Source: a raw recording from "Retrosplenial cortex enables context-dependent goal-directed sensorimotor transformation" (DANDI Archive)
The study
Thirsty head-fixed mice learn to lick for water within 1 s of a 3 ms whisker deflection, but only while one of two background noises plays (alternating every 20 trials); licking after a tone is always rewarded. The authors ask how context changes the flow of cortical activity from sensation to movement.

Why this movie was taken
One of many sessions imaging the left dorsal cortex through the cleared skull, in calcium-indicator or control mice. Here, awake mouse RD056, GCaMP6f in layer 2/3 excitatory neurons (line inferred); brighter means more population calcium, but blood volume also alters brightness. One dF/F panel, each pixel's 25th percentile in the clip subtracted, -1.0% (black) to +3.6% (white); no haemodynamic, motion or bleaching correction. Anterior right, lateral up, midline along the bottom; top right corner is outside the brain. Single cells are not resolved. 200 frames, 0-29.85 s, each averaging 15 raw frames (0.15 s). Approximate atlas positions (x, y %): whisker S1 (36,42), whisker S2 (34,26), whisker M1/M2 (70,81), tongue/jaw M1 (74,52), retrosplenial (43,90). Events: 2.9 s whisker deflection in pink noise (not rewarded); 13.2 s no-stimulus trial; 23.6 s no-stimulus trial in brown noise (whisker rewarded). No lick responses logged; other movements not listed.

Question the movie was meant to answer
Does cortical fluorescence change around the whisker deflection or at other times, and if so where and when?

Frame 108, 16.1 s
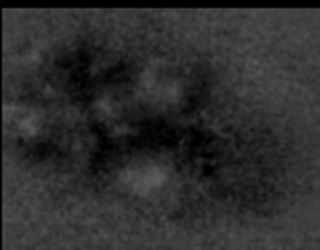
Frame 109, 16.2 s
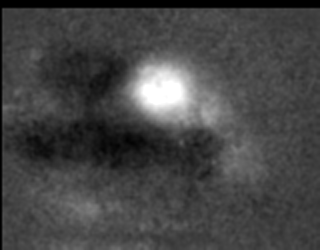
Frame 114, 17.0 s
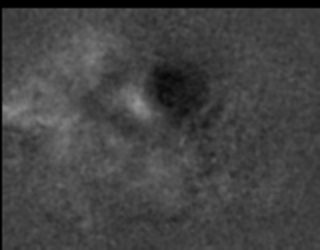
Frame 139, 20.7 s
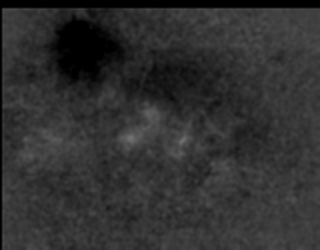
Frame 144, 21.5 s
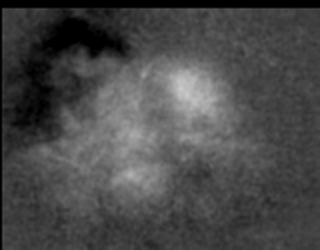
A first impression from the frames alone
A repeated two-hub motif: auditory and anterior S1 active together while visual cortex is low. Seen: at 13.5 s, 22.9 s, 23.7-23.9 s and 25.5 s a compact auditory focus and an anterior S1 patch are raised together, while tissue in or near visual cortex is below its surroundings (weakly at 22.9 and 25.5 s). The notes describe these events one by one but do not name the shared configuration. Inference: the areas may share thalamic or movement-related input, or a long-range link, with visual cortex suppressed or recovering. The last three examples lie within 3 s and are not independent, and visual darkness at 13.5 s is partly left over from the 12.6-12.8 s trough.

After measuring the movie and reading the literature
Hearing–touch–vision pattern not shown to recur
Probable hearing and touch areas of one mouse's cortex rise together a little more than chance, but a dim visual area accompanied only two of the four reported moments, so a repeated three-area pattern is not shown, although two real instances cannot be ruled out.

The tests that would decide this (whole-session recurrence, face video, sound times, blood correction) cannot be run here. Within this clip, two of the four reported moments fit the described configuration: 13.5 s, where the visual area is merely lower than the rest, and 23.85 s, the one strong example. At 22.95 s the chosen visual disc is at the frame-wide value and S1 soon falls to baseline while auditory stays bright, although a more medial posterior spot is dark. At 25.5 s visual is above the frame-wide value. With the auditory focus masked, 13.5 s resembles 23.85 s but neither of the others.

Auditory and anterior S1 are not independent. Their raw correlation of 0.30 exceeds every time-shifted version, and S1 is raised at the six auditory peaks (p=0.028). This goes against a pure-chance reading, which I first held. But the link disappears when the frame-wide signal is removed, and visual cortex is also raised at auditory peaks (p=0.011), opposite to the proposed trough. So what they share looks like a widespread fluctuation, and a similar raw co-rise in the GFP control means blood or movement may contribute to it.

The three-area configuration itself occupies six frames in two episodes, against 3.8 expected (p=0.23). Four of 72 threshold variants reach p<0.05 without correction, about what many overlapping tests would give. Injected triples show that three events would be detected 96% of the time but two only 62%, so two genuine instances are not excluded. Anterior S1 has ten peaks, only one with strong auditory activity; at 16.35 s S1 is equally bright with auditory silent and visual low. None of five other movies shows the triple above chance.

Inference: separate area events on a shared fluctuation sometimes overlap. Cause is untested. The auditory rise at 22.95 s may reflect the pink-to-brown noise change, since the paper reports rapid auditory activation at context changes, but the switch time is not available. Twitch-like movements are another candidate. Both fitting moments follow no-stimulus trial times by about 0.3 s, but the two testable catch trials in other GCaMP movies show no such joint rise.

Excerpting and post hoc choice of frames could make overlap look like a motif. The constant per-pixel baseline could not create the correlations, but display clipping flattens the largest peaks.

The paper's spontaneous-correlation analysis lists no auditory or visual seed. The nearest opened work, on spontaneous mesoscale motifs, covers the general phenomenon. Nothing new is established here.

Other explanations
1. Sound-driven auditory input from the change of background noise (about 30% as contributor to the 22.9-24 s bout; compatible with the best explanation). For: trial labels place the pink-to-brown change before 23.6 s, and the paper reports rapid auditory-cortex activation at context change. Auditory jumps from 0.12 to 2.33 between 22.65 and 22.95 s. Against: the switch time is not available; the jump precedes the trial by 0.65 s; the pink-labelled period offers no such cause at 13.5 s. Untested.
2. Movement or arousal raising both regions (about 35% for 23.85 s, 20% as common cause). For: raw shared fluctuation; whisking twitches modulate auditory neurons. Against: no large edge shift, no logged licks, and frequent dissociation. Face video not available: untested.
3. Trial timing or cue: 13.5 and 23.85 s follow no-stimulus trials by about 0.3 s (auditory percentiles 0.99 and 0.86; S1 0.90 and 0.99), 2 of 2 in this clip. Against: 0 of 2 testable catch trials in the other GCaMP movies show a comparable joint rise (S1 percentiles 0.39, 0.23). About 8%.
4. Specific two-hub coupling with visual suppression: about 4%. For: the few nominal p<0.05 variants. Against: the counts above, and visual raised at auditory peaks.
5. Blood volume or movement as the whole of the compact bright events: about 3%. The auditory SD is 0.89 here against 0.29 in GFP (one clip each). As a contributor to the shared fluctuation and dark patches it is much likelier, since GFP also shows raw auditory-S1 co-rise (r=0.40).

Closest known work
Nearest: PMC5328594 (opened in passages), spontaneous mesoscale motifs in awake and anaesthetised mice, largely attributed to intracortical projections. Same kind of phenomenon; this triad not found in the passages read. What is left as new here: nothing established.
PMC13313688 (opened): same dataset; auditory activation at context change and seed correlations among task areas, not this triad.
PMC6544434 (opened in passages): auditory cortex input suppresses V1 in darkness, excites it in light. Sound-evoked, no S1; here visual is on average raised at auditory peaks.
PMC9905016 (opened in passages): sound-evoked V1 activity explained by small movements; electrophysiology.
PMC13326863 (opened in passages): whisking twitches modulate about 6% of auditory neurons; cellular scale.
PMC5883328 (opened in passages): arousal depolarises then hyperpolarises Au and V1 and only hyperpolarises S1b and LM; a different combination.

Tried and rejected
My first draft said the areas overlap only by chance; this was too strong, because the raw auditory-S1 correlation exceeds all shifts, and I withdrew it. Tests run: triple and pair coincidence, raw and globally regressed; independent and joint shifts; 16 ROI choices; 72 threshold variants; injected triples for power; peak-triggered means; pattern similarity with auditory masked; alternative posterior disc (triple p=0.37 raw, 0.14 regressed); trial locking; corner and edge movement; seed maps in six movies.
Needed but not possible here: whole-session recurrence, face or whisker video, sound-switch time, haemodynamic channel.
Processing: this is an excerpt of 30 s, chosen frames were picked post hoc, and 0.15 s averaging hides order within a frame. The 25th-percentile baseline is one constant per pixel, so it cannot create temporal correlations but does set what looks dark between areas. The display clips auditory at frames 158-161 (high) and 138-142 (low) and S1 at 109-110 and 160, so the largest peaks are underestimated.
Searches did not turn up this triad; they match titles and abstracts only, so this is not evidence of novelty.

